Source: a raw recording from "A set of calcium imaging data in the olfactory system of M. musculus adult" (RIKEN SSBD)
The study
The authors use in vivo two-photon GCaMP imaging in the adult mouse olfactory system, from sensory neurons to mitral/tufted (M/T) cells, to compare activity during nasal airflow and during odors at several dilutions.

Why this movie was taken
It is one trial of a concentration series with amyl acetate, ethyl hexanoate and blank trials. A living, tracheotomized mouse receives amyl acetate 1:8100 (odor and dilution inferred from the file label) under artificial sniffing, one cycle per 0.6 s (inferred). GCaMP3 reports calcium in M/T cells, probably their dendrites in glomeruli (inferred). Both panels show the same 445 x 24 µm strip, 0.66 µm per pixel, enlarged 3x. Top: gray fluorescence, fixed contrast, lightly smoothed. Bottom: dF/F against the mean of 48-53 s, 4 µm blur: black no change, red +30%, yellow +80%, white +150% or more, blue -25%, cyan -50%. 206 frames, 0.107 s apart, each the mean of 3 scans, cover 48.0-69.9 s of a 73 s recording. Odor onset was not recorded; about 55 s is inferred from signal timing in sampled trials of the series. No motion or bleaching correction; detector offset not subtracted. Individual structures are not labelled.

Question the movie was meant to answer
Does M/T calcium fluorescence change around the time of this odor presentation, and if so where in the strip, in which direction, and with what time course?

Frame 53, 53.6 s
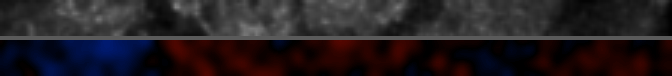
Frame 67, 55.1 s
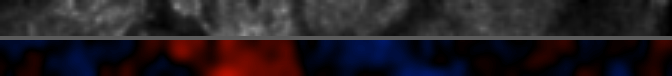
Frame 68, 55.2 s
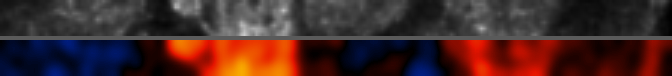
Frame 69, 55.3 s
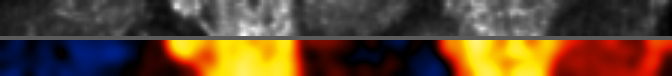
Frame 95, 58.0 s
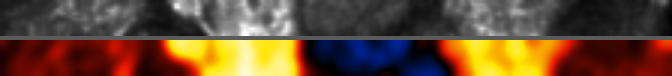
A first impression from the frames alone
Brief excitation of one flank before suppression, so the middle glomerulus is not uniform. Frames: from 55.2-55.3 to 56.1 s the flank next to the central glomerulus is modestly above baseline while the core is near or below it. By 56.8 s the same flank is below baseline, although the central glomerulus is still at the display ceiling. Scattered light from the neighbor should have stayed while the neighbor stayed bright, so simple spillover fits poorly. Inference: some tufts get a short excitation (direct weak input, glutamate spillover or external tufted cell drive) before inhibition arrives, or excitation and inhibition reach different subcompartments.

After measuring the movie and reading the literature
Brief odor-specific spot inside a suppressed glomerulus
When amyl acetate arrives, most of one glomerulus in the mouse olfactory bulb goes quiet, but a small patch about 20-30 µm inside its edge lights up for about one second, in both amyl acetate trials and in neither ethyl hexanoate trial nor the blank; whether that patch belongs to this glomerulus is unknown.

What cannot be settled comes first: one thin plane, one animal and one trial per condition do not show which cell the spot belongs to, and a simple account of the broad flank transfers poorly between trials (3 of 12 predictions within 3 points).

With air alone this glomerulus follows every artificial sniff, flank and core alike. In all four odor trials the rhythm falls sharply for the first three seconds and the core dims; with amyl acetate it then recovers to roughly half. The blank shows neither.

The first reader saw the flank facing the bright neighbour rise before falling. That is there: about +10 to +20% for a second, near zero by 57 s, slightly negative later. It occurs in 2 of 2 amyl acetate trials and in 0 of 2 ethyl hexanoate trials and 0 of 1 blank.

The reader's argument against spillover fails. The display tops out at +150%; the neighbour actually falls from about 250% to 180% by 57 s and 115% by 59 s. A falling share of it, added to a deepening common suppression, can cross zero. Fitted outside the first second, that sum predicts the flank's first second at or above what is seen in 4 of 4 odor trials, so no extra flank excitation is required. Against this, weights learned from ethyl hexanoate under-predict the 1:2700 flank, the share drifts upward in that trial, and one of the dark gaps I first counted as spillover brightens in the blank as well. A truly less-inhibited flank therefore stays possible.

One part is not explained. A patch about 20-30 µm inside the border, 4-11 µm wide and cut by the strip edge, rises 23% and 29% in the two amyl acetate trials and is below baseline in the other three, after trials were aligned for framing differences of up to 4 rows. It was the strongest brief local excess of 51 boxes tested in each amyl acetate trial. Against reading it as a wholly separate event, ethyl hexanoate leaves the same place 6-12 points less suppressed than its surroundings, and once suppression is added back its decay is only modestly faster than the neighbour's.

Averaging three scans and light smoothing blur time and space but could not make a spot in only the amyl acetate trials; out-of-focus fluorescence from an odor-responsive structure above or below could. The spot is seen; its cause is untested. I favour a crossing or overlapping process over a tuft of this glomerulus.

Nearest opened paper: sister mitral/tufted cells with mixed excitation and inhibition (PMC5890244). What is left as new is a small, repeatable location, from two trials in one animal. The source paper was not available.

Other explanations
Flank tufts truly excited then inhibited, or less inhibited than core: about 35% for the broad flank; a less-inhibited flank would also give unequal trial weights, and the movie cannot exclude it.
Spillover alone for the spot: about 10%; it lies beyond dimmer pixels, and no trial's weights predict it (observed 25.1 and 22.6, best prediction 12.9 and 5.8). Against my reading: once common suppression is added back, its ratio to central falls only from 0.17 to 0.08 in Aa8100 and from 0.19 to about 0.14 (noisy) in Aa2700, so its faster decay is modest, and the fast-adapting x 645-660 edge fits about as well as central.
Ordinary sniff peak: excluded for the spot; early excess is at least 10 baseline SDs.
Framing or motion: framing differs by up to 4 rows between trials, but Ehx300 is framed like Aa2700 (-3 vs -4 rows) and the blank like Aa8100 (0), and the spot is absent in both; within-trial shift at most 1 px. Axial movement not measured.
Glutamate spillover, external tufted drive: not testable.

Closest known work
Nearest: PMC5890244 (passages opened), sister M/T cells of the M72 glomerulus give diverse excitatory and inhibitory responses to one odor. Same: mixed signs within one glomerular unit. Differs: recordings from identified sister cells in awake mice; here an unidentified patch in a tuft image. Left as new: only the location and about 1 s duration of an odor-specific patch inside a suppressed glomerulus.
PMC6265328 (passages opened): odor-specific microdomains in glomeruli, about 4.8% in controls. Differs: sensory-axon reporter.
PMC3610170 (passages opened): diffuse odor signal around M/T hotspots under anesthesia, ascribed to lateral dendrites. Differs: not inside a suppressed neighbour.
PMC11908152 (passages opened): M/T glomeruli excited or suppressed by odor; whole glomeruli.
PMC6597857 (passages opened) and PMC4219419 (passages opened): timing and adaptation of M/T cells; not within-glomerulus maps.

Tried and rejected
Ordinary sniff peak and lateral motion for the spot (rejected). A dark-gap argument for spillover using x 575-610 (dropped: it rises in the blank too). Unregistered comparison of the same rows (replaced by registration). The fine-map match as evidence of odor specificity (weakened: pairs outside the spot correlate up to 0.42). Attribution to a particular other region's time course (undecided). Detector smear along rows: inconclusive.

